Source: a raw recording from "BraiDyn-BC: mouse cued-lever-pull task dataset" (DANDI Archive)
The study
The collection links cortex-wide calcium imaging to behaviour while water-restricted, head-fixed mice learn, over 15 sessions, to pull a lever with the right forelimb within 1 s of a tone and hold it for water.

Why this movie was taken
It is one of many sessions, not chosen for its content: training day 2, awake female VG1-GC#125 (VGluT1-Cre::Ai162, 196 days old). GCaMP6s in excitatory neurons reports population calcium activity, not single cells, through the intact skull. Olfactory bulbs at top, visual cortex at bottom, left hemisphere on the left. Left panel: blue-excited fluorescence, fixed contrast. Right panel: blue minus violet dF/F (brighter = more active), relative to each pixel's 25th percentile in this clip, -5.8% (black) to +26.2% (white); some blood-flow signal remains on vessels. Each of the 199 frames averages 9 raw frames (about 0.3 s), covering 0 to 59.4 s; faster events are blurred. Spatial scale not recorded. Tones (0.2 s) followed by successful pulls: 3.9, 35.0 s; water: 4.1, 35.5 s. Many pulls occur outside these trials, the longest bouts at 6.0-8.4, 22.6-25.9 and 37.0-41.0 s; licking is logged mainly at 3.4-12.0, 20.1-30.2, 33.8-43.0 and 51.0-56.9 s.

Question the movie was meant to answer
Does activity across the dorsal cortex change around tones, pulls, licking and water, and if so where and when?

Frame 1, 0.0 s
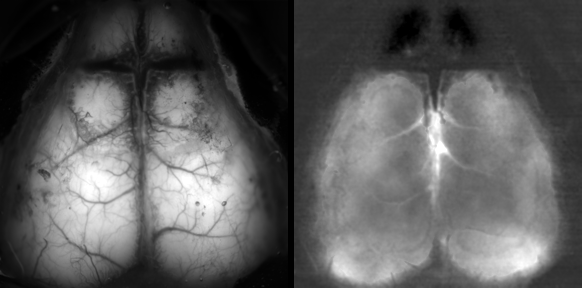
Excitatory neurons across both hemispheres of the dorsal cortex carry GCaMP6s, which brightens when spiking raises intracellular calcium, so each patch reports the summed activity of many cell bodies, dendrites and axons. Frontal and motor areas help plan and drive the forelimb and tongue, somatosensory areas behind and lateral to them receive touch and limb feedback, and visual and retrosplenial areas lie posteriorly. Long-range, callosal and thalamic connections, together with arousal signals, couple these areas. The experiment asks how this network responds to the tone, the lever pull, licking and water in a mouse only beginning to learn the task.

No tone or pull has occurred yet, but one lick contact is logged at 0.0 s, and the cortex is not uniformly quiet. Posterior and posterolateral visual cortex on both sides is the most elevated tissue, while medial motor, somatosensory and parietal territory sits lower and the lateral margins are intermediate. This could be spontaneous, related to movement or arousal, or visually driven; one frame cannot decide. Both olfactory bulbs contain patches well below their usual level for this clip. The bright midline sinus and its tributary veins probably reflect residual blood signal, so I would not read them as neuronal firing.

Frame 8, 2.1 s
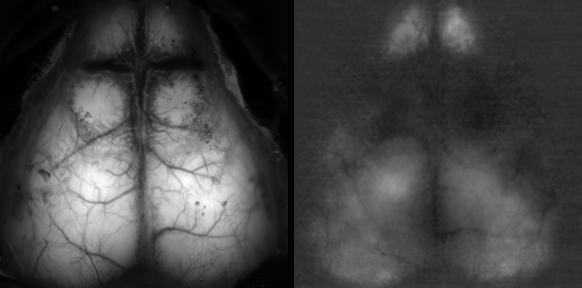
Excitatory activity rises in visual and medial somatosensory cortex on both sides and fades before the first tone. Visual cortex peaks at about 0.6-0.9 s. A compact focus in left medial somatosensory cortex, probably hindlimb or trunk territory, emerges from 0.3 s and is strongest at 0.9 s, while the right hemisphere shows a broader band reaching back toward visual cortex. Frontal and motor areas dim first and are the lowest cortex by 2.1 s, leaving only a weak posterior remnant; slow GCaMP6s decay probably stretches this tail.

No tone or pull is logged, but the load sensor averages 1.8 times the session mean over these 2 s. A body or postural movement is therefore a likelier cause than purely spontaneous activity, though the timing within those 2 s is not recorded. The olfactory bulbs switch from low to elevated between 0.6 and 1.2 s and stay up, rising about a second after somatosensory cortex, perhaps through sniffing or odour input.

The bright sinus and veins fade within 0.3 s, too fast for ordinary blood-volume change; a brief pressure change or shift of the brain during movement is one guess.

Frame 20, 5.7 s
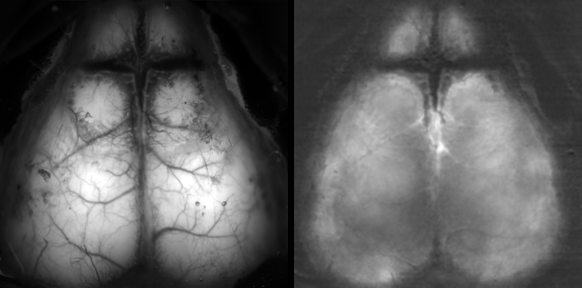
The excitatory network first goes quiet, then recruits frontal and lateral cortex on both sides around the first trial. The posterior activity, still clear at 2.1 s, has gone by 2.7 s, and visual cortex and olfactory bulbs fall well below baseline by 3.3 s. Activity then jumps across both hemispheres at 3.6 s and peaks at 3.9 s, strongest in frontolateral motor and lateral somatosensory areas. The jump comes after licking begins (3.4 s) and before the tone (3.9 s) and pull (4.0 s), so the tone did not start it; tongue drive, preparation of the forelimb and arousal are likelier.

Frontal activity subsides by 4.5 s, leaving limb somatosensory and visual activity. The compact left focus lies medial to and behind the usual forelimb area, so it may carry hindlimb or trunk input. It also appeared earlier without a logged pull. Posterolateral areas strengthen by 4.8-5.1 s, before a second, broader rise from 5.4 s, just ahead of the pull bout at 6.0 s and while the load sensor reads more than twice its average.

The sinus and veins brighten with both rises, at 3.3-3.6 s and again from 5.4 s, so residual blood signal or brain movement may inflate them.

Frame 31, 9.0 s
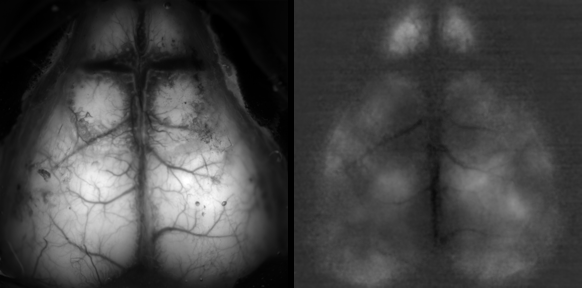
The broad excitatory surge condenses into a bilateral somatosensory response during the pull bout, then fades. From 6.3 s two compact medial foci emerge, peaking near 7.2 s on the right and 7.2-7.8 s on the left, while surrounding motor and frontal activity falls. Because the foci are nearly mirror-symmetric although the task uses the right forelimb, and sit where hindlimb cortex would be expected, they probably represent hindlimb or trunk input from postural bracing, with callosal coupling possibly contributing.

Smaller lateral foci, possibly orofacial, stand out by 7.2-8.4 s, and a brief right frontal patch appears at 8.4 s. By 9.0 s, after the bout, the medial foci are much weaker although licking continues, and the load sensor falls to half its average over 8-10 s, so they follow body movement better than licking; a right posterolateral patch now stands out. The olfactory bulbs dim by 6.3 s and recover by 9.0 s, opposite to cortex here. The sinus and veins go from bright to dark, so blood signal may exaggerate the overall decline, but it cannot readily explain the compact foci.

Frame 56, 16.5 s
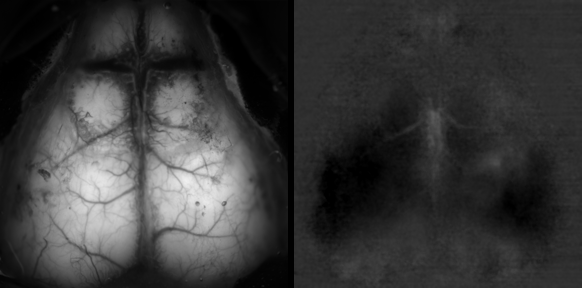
The excitatory network swings through a cortex-wide trough, a front-to-back surge and a second trough. At 10.2 s lateral and posterior cortex fall well below baseline although licking is still logged, so licking alone does not keep these areas active. Frontolateral motor cortex on both sides recovers first, by 10.8 s, around a brief pull at 10.6 s. The medial somatosensory foci follow, reaching a plateau at 11.4-12.3 s and standing out more sharply by 12.6 s as frontal activity fades. This order fits motor drive followed by limb and postural feedback.

At 13.8 s frontal and orofacial cortex rise again with the next logged pull (13.9-14.8 s), with the left focus still distinct. Short pulls at 12.4 and 13.9 s, and body movement at twice its average over 12-14 s, probably explain why somatosensory activity outlasts the licking bout. The raw fluorescence also brightens at the foci, supporting a GCaMP response. By 16.5 s lateral somatosensory and posterolateral cortex are lowest, while the sinus stays slightly bright, so vessel signal does not simply track cortex.

The olfactory bulbs are bright alongside cortex at 12.6-14.1 s, then outlast its decline at 15.3 s, so they are not consistently opposite to it.

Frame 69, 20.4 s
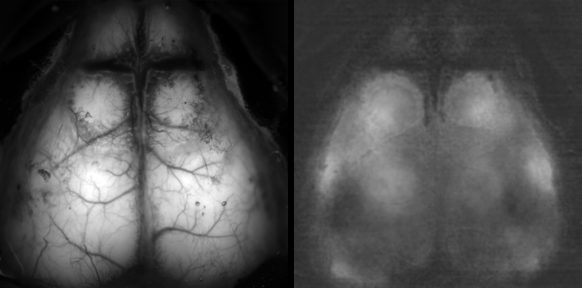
The excitatory network fires two bilateral frontolateral surges separated by a trough. Frontal motor cortex on both sides starts to rise at 16.8 s and peaks at 17.1 s, with lateral somatosensory and posterior visual cortex. The frontal peak is gone by 17.7 s while activity spreads more evenly behind it. By 18.6 s most cortex is low, leaving medial somatosensory foci that are stronger on the right; these become the deepest trough at 19.8 s, when frontolateral cortex is already slightly elevated.

At 20.4 s, just after both licking and pulling resume (20.1 s), frontal and lateral, probably orofacial, areas surge together and the left medial focus returns, also brightening in raw fluorescence. This fits tongue, jaw and forelimb drive with touch feedback. The 17.1 s surge likewise has movement beside it: a lick contact at 16.8 s and a pull starting at 17.4 s, after the frontal peak. It could therefore include preparation for the pull. Neither surge follows a tone or scheduled water, so the similar 3.6-3.9 s pattern need not be a tone or reward response.

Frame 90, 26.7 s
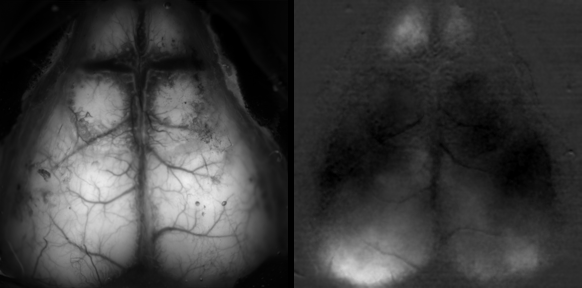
The excitatory network moves from frontolateral to somatosensory activity across the pull bout, then shifts its peak to visual cortex. After a dip at 21.6 s that spares a right medial somatosensory arc, frontal and lateral areas rise again at 22.2 s and peak at 22.5 s, just ahead of the pull bout (22.6 s). By 23.4 s they subside and broad medial somatosensory territory rises on both sides. This roughly repeats the first bout's order, consistent with motor drive followed by limb and postural feedback. Pulling continues at 24.6 s with only a modest left focus, so activity does not scale simply with lever movement.

At 25.8 s, as the bout ends, the whole cortex is active, most strongly visual areas. Body movement is at its highest for the clip over 24-26 s, so movement-linked arousal or visual input could contribute. By 26.7 s frontolateral and lateral somatosensory cortex are below baseline despite logged licking, as body movement drops to a third of average; licking is thus not a sufficient explanation for the 20.4 s surge. Visual activity persists, stronger on the left. Vessels turn from bright to dark, so blood signal may deepen this trough. The olfactory bulbs stay elevated, then fade on the right.

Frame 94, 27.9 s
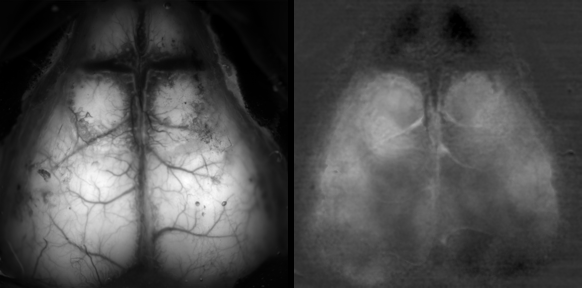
The excitatory network swaps a posterior pattern for a frontolateral one. Lateral somatosensory cortex first sinks deeper on both sides at 27.0 s, while visual activity lingers on the left and fades on the right. Frontal motor cortex starts recovering by 27.3 s, and a small right lateral focus, possibly orofacial, appears at 27.6 s. Within the next 0.3 s frontal and lateral areas surge on both sides, including a left patch just behind the frontal motor area, while medial somatosensory and right visual cortex stay low.

Logged licking continues through both trough and surge, so licking alone does not set the state. There is no tone or water, but a brief pull is logged at 28.5 s, so the surge could be preparation for it; facial movement or arousal could also contribute. The vessels flip from dark to bright with the surge, so blood signal or brain motion may inflate it, but the regional pattern argues against a purely global artefact.

The olfactory bulbs sink along with cortex by 27.0 s but do not share its recovery: they are still low as the frontal surge arrives.

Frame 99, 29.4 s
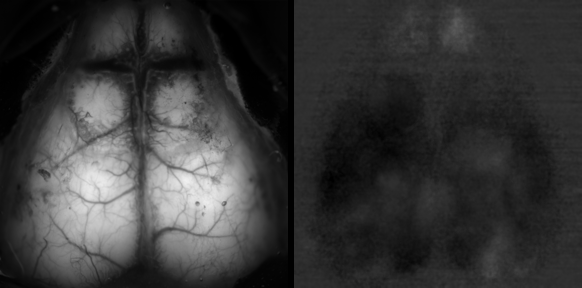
The excitatory network completes a front-to-back sequence in about 1.5 s, then falls quiet. Frontolateral activity extends backward by 28.2 s, and medial somatosensory cortex joins on both sides by 28.5 s, when a brief pull is logged. Frontal areas then fade first, leaving somatosensory and right visual activity at 29.1 s. This repeats the pull-bout order with only a momentary pull, so the sequence is not specific to sustained pulling. A brief movement preceded by motor preparation and followed by touch or limb feedback is a likely cause, though a spontaneous travelling pattern is possible.

The right somatosensory focus sits farther forward and more lateral than the left one, where forelimb cortex would be expected, so the two may represent different body parts rather than one mirrored postural response.

By 29.4 s left motor and lateral somatosensory cortex are deepest below baseline despite logged licking. The decline takes little longer than GCaMP6s allows (half-decay roughly 0.4-0.65 s in other transgenic mice [PMC4177405]), so falling activity can explain most of it; residual blood signal may add, since vessels had turned from bright to dark by 28.5 s. The olfactory bulbs reach their low at 28.5 s and rebound, more on the right, as cortex falls.

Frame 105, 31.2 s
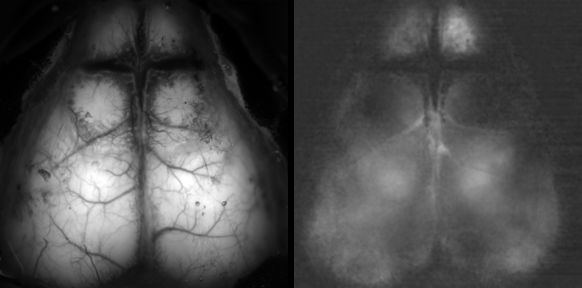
The excitatory network runs a second front-to-back sequence, its frontal peak about 2.1 s after the last one. Left lateral and posterior cortex bottom out at 29.7 s. Frontal motor, retrosplenial and right lateral, possibly orofacial, cortex then lead at 30.0 s, and a frontolateral surge follows on both sides at 30.3 s while visual cortex stays low. Medial somatosensory cortex takes over as frontal activity fades, left first by 30.6-30.9 s, then right, with visual cortex recovering by 31.2 s. The surge falls between the end of the licking bout (30.2 s) and a short pull (30.5-30.9 s), so forelimb preparation followed by limb feedback is a likely reading, though an internally generated pattern is possible.

Retrosplenial cortex keeps its activity while its neighbours are low at 29.7-30.0 s and loses its contrast only because they rise to match it; its wedge is broader than the sinus, so vessel signal alone cannot explain it.

The right hemisphere now shows a compact focus mirroring the left plus a more forward patch, supporting two body representations, probably hindlimb or trunk and forelimb. The olfactory bulbs plunge during frontal recruitment, then rebound, more on the right.

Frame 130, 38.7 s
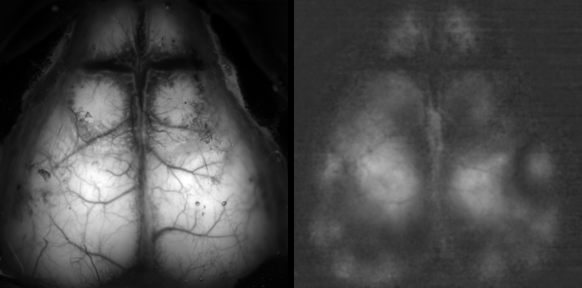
The excitatory network quiets, then surges twice around the second trial. Medial somatosensory cortex drops by 32.4 s, and by 33.6 s right lateral somatosensory and posterior visual cortex lie below baseline, while medial frontal and retrosplenial cortex stay elevated and both olfactory bulbs are low. Frontolateral cortex on both sides then surges at 33.9-34.2 s, as licking resumes (33.8 s) and 0.8 s before the tone. The medial somatosensory foci follow at 34.5-35.4 s. Frontal activity falls throughout the tone (35.0 s) and is back at baseline at the pull and water (35.5 s), so neither tone nor this brief pull brought a frontal surge; licking, pull preparation or arousal drives this sequence better than sound. At 36.0-36.3 s, after water, activity is still weak.

Frontolateral cortex surges again from 36.6 s and peaks at 36.9 s, just before the long pull bout (37.0 s); delayed reward or licking effects cannot be excluded, and bright vessels suggest blood signal or motion adds to this. Somatosensory cortex takes over at 37.2-37.5 s, and by 38.7 s its foci persist while frontal activity has faded. The left response extends farther forward and laterally, as expected if right-forelimb feedback joins a bilateral postural response. A right lateral focus, probably orofacial, also stands out.

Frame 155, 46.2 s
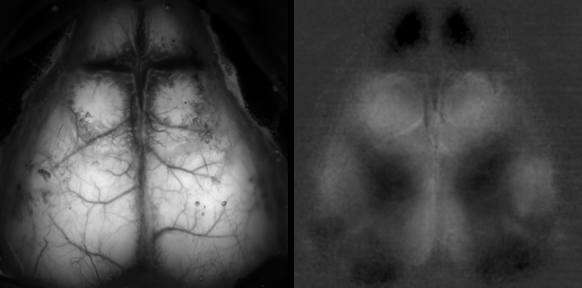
The excitatory network holds a bilateral somatosensory state through two pull bouts, quiets, then switches to a nearly opposite pattern. Frontal activity stays weak from 39.9 s while the medial foci persist, and body movement runs at about twice its average. Right visual cortex rises briefly at 41.1 s. When pulling resumes (42.3-44.4 s) the right forward patch, probably left-forelimb cortex, strengthens at 42.6-42.9 s, suggesting fresh limb or postural input, and frontal and lateral areas rise modestly at 43.2 s. Activity is weaker and more diffuse by 43.8 s, and by 45.0 s, after the pulls, most cortex is at or below baseline.

By 46.2 s frontal motor, retrosplenial and lateral, possibly orofacial, cortex are active on both sides, while medial somatosensory and visual areas are low. Licking and pulling are logged from 46.4-46.5 s, so this pattern immediately precedes movement and may reflect preparation or an arousal change, as at 30.0 and 33.6 s. In resting rats, retrosplenial and medial frontal areas also co-activate [PMC9931216].

The olfactory bulbs stay bright until 44.4 s, then plunge by 45.3 s along with somatosensory cortex, about a second before frontal cortex activates; a change in breathing or sniffing is one possible link.

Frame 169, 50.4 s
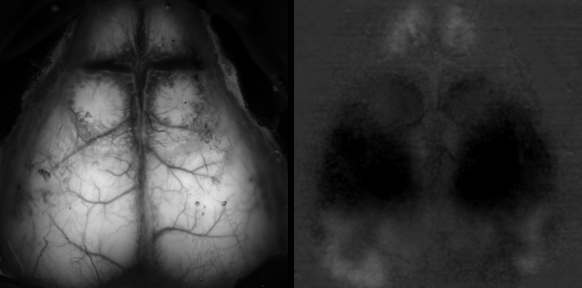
The excitatory network runs another front-to-back sequence, this time during a short unrewarded bout of pulling (46.5-47.8 s) and licking (46.4-47.1 s). The frontal-retrosplenial pattern gives way at 46.8 s to a bilateral frontolateral surge with compact lateral, possibly orofacial, foci and active posterolateral visual cortex. By 47.7 s frontal activity has faded, leaving somatosensory cortex, strongest in a right posterior band, and weaker medial foci remain at 48.3 s. No tone or water is present, so neither is needed for this order; tongue and forelimb drive followed by feedback fits it.

Low activity then moves between areas: frontolateral at 48.3 s, visual at 48.9 s. At 49.5 s retrosplenial cortex stands out on both sides, with weak medial frontal activity, while visual cortex stays low; a momentary pull is logged at 49.6 s. The pattern resembles that of 46.2 s but no full frontolateral surge follows at once. Both somatosensory cortices are deepest by 50.4 s as posterolateral visual cortex recovers, more on the left. Reduced input is likely, though delayed blood-flow signal could deepen these troughs.

The olfactory bulbs rebound by 47.7 s as frontal activity subsides.

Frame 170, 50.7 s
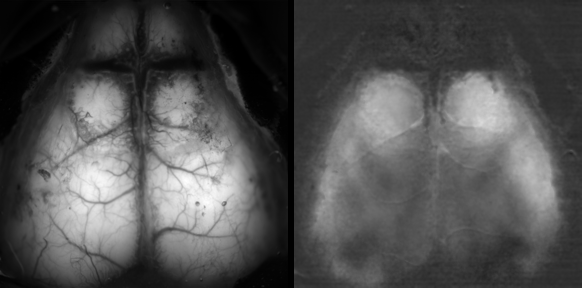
The excitatory network jumps from its somatosensory trough into another bilateral frontolateral surge within 0.3 s, just before both licking and pulling are logged (51.0 s). Frontal motor cortex leads, more strongly on the right medially, and a lateral band on both sides, probably including orofacial somatosensory cortex, rises with it. Preparation of tongue, jaw and forelimb, or the first movements before the sensors detect them, could explain this pattern. No tone or water coincides, so the movement appears self-initiated.

Medial somatosensory cortex also recovers from its deep low but remains well below frontal activity, while parts of posterolateral visual cortex stay low. This selectivity argues against a purely global artefact. However, the tributary veins brighten too, so blood signal or brain motion probably inflates the widespread recovery.

The olfactory bulbs drift from slightly elevated back to baseline as frontal cortex activates, a much weaker change than the lows at 30.3 and 46.2 s.

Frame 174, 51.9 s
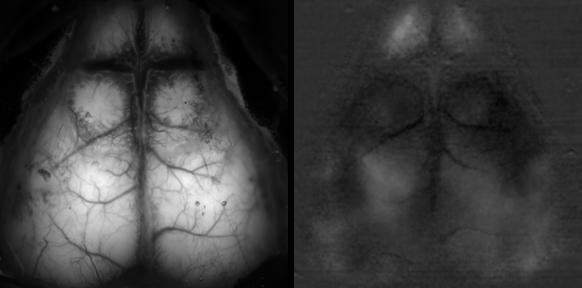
The excitatory network completes another front-to-back sequence, its frontal phase ending within a second of the onset of licking and pulling. The frontolateral surge peaks at 51.0 s, strongest in right frontal motor and right lateral, probably orofacial, cortex, while visual cortex sinks, especially on the right. By 51.3 s frontal activity is fading, paired medial somatosensory foci appear and posterior visual cortex recovers. By 51.9 s frontal cortex is below baseline, lowest along its right lateral edge, leaving a left medial somatosensory focus and weak, diffuse right posterior activity.

Licking is logged until 56.9 s and pulling until 52.9 s, so this frontal burst accompanies the start of movement and does not last as long as either, consistent with initiation or an arousal change followed by limb or postural feedback. Frontal signal halves or more in each 0.3 s step after the peak, faster than the average GCaMP6s half-decay of about 0.4-0.65 s in other transgenic mice [PMC4177405], and the tributary veins turn from bright to dark by 51.6 s, so blood signal or brain motion probably exaggerates the collapse.

The olfactory bulbs are lowest at 51.3 s, then rebound as frontal cortex falls, this time more on the left, so the earlier right bias is not fixed.

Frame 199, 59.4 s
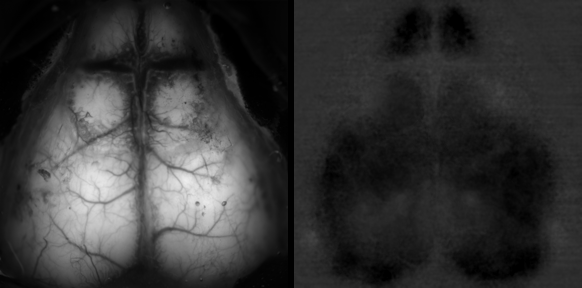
The excitatory network repeats its trough and front-to-back sequence, then ends the clip in another trough. At 52.8 s, late in the pull bout, frontal, medial somatosensory and right forward cortex rise together, with paired lateral foci set farther back than the orofacial ones, probably in whisker cortex. By 54.3 s, with a short pull, activity is weaker and more frontal. Medial somatosensory cortex falls deepest at 55.8 s, although licking is logged until 56.9 s. Frontolateral cortex surges on both sides at 57.0 s, as pulling restarts (56.7-58.0 s), and by 58.2 s the left medial focus, right forward patch and lateral whisker territory, strongest on the right, have replaced it. Bright vessels at 57.0 s suggest blood signal or motion inflates the surge, but not the later foci. By 59.4 s lateral somatosensory and posterior visual cortex are lowest.

The olfactory bulbs are bright at 58.2 s but plunge with cortex at 59.4 s, so they are not reliably opposed to it. Across the clip, most frontal surges lie close to the onset of a pull, long or brief, and the rest occur during pulling or as licking starts. The sequence thus fits self-initiated movement and its feedback, possibly with arousal, better than tone or water.

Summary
Excitatory neurons across frontal-motor, somatosensory, visual and retrosplenial cortex form a coupled network, and GCaMP6s reports their pooled activity. This network alternated between bilateral surges and troughs. It began with visual and medial somatosensory cortex most active (0.3-1.2 s), probably with body movement, and fell quiet by 3.3 s. A frontolateral surge began at 3.6 s, just before the first tone, and compact medial somatosensory foci, probably hindlimb or trunk, followed during the pull bout (7.2-7.8 s).

Similar front-to-back sequences appeared at 10.8-12.3, 22.5-23.4, 28.2-29.1, 30.3-31.2, 34.2-35.4, 36.9-38.7, 46.8-47.7, 51.0-51.9 and 57.0-58.2 s. On average somatosensory cortex lagged frontal cortex by about 0.3-0.6 s. Motor preparation and drive followed by limb, postural or orofacial feedback would explain this order. Retrosplenial cortex stood out with weaker frontal activity at 30.0, 33.6, 46.2 and 49.5 s, each time shortly before a logged pull or lick. Deep troughs came between surges (10.2, 19.8, 29.7, 50.4, 59.4 s). Vessel brightening during several surges, and darkening in some troughs, suggests blood signal or brain motion exaggerated these swings.

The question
Partly answered. Activity changes around pulls and licking. Of 18 sharp frontal rises, 15 fell within 0.75 s of the onset of a logged pull, against 45% expected by chance; the others came within pull bouts (24.6, 52.5 s) or as licking resumed (33.9 s). Frontal activity often rose 0.3-0.6 s before the lever moved (5.4, 22.2, 27.9, 36.6 s), then medial somatosensory cortex took over (7.2, 23.4, 37.5 s). Somatosensory activity also followed whole-body movement on the load sensor (r = 0.71 in 2 s bins). Neither behaviour fixes activity: cortex falls low during logged licking (10.2, 26.7, 29.4, 55.8 s), and frontal activity was at baseline during the brief rewarded pull at 35.5 s.

No tone or water response is evident. The first frontal rise began before the tone (3.6 against 3.9 s); around the second tone (35.0 s) frontal activity was already falling and stayed low through water until 36.3 s. Two trials, overlapping movement and 0.3 s averaging cannot exclude small or brief responses, or show learning.

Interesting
1. The front-to-back sequence recurs with long and momentary pulls, and here always near logged pulling or licking. Yet in a resting recording of the same mouse before training, large frontal surges (5.4, 18.3 s) occurred without logged pulls or licks and with little load-sensor movement. It could be a motor-to-feedback cascade or an internally generated pattern that sometimes ends in movement. I am confident that it repeats, but unsure of its cause. Face and body video with pupil tracking, then sensory block or frontal silencing, would separate these.

2. The olfactory bulbs rise about 0.6 s after medial somatosensory cortex (r = 0.65), and are often low when frontal cortex activates (30.3, 46.2 s), though this opposition is weak (r about -0.3). The same lag appears at rest (r = 0.82) and, more weakly, on day 9. Sniffing that accompanies body movement might drive them. I am moderately confident of the lag, but less so that it is neuronal. Recording respiration, with GCaMP-free controls, would test this.

3. Right somatosensory cortex has a forward patch beside the focus that mirrors the left one (31.2, 42.9, 58.2 s), although the task uses the right forelimb. Its position relative to the focus matches forelimb against hindlimb cortex, so left-forelimb bracing is a good guess. The left hemisphere responds at the matching site too (37.2 s), less distinctly. I am moderately confident of two sites and less sure of their identity. Touch-mapping each limb and the trunk, with video of both forepaws, would identify them.

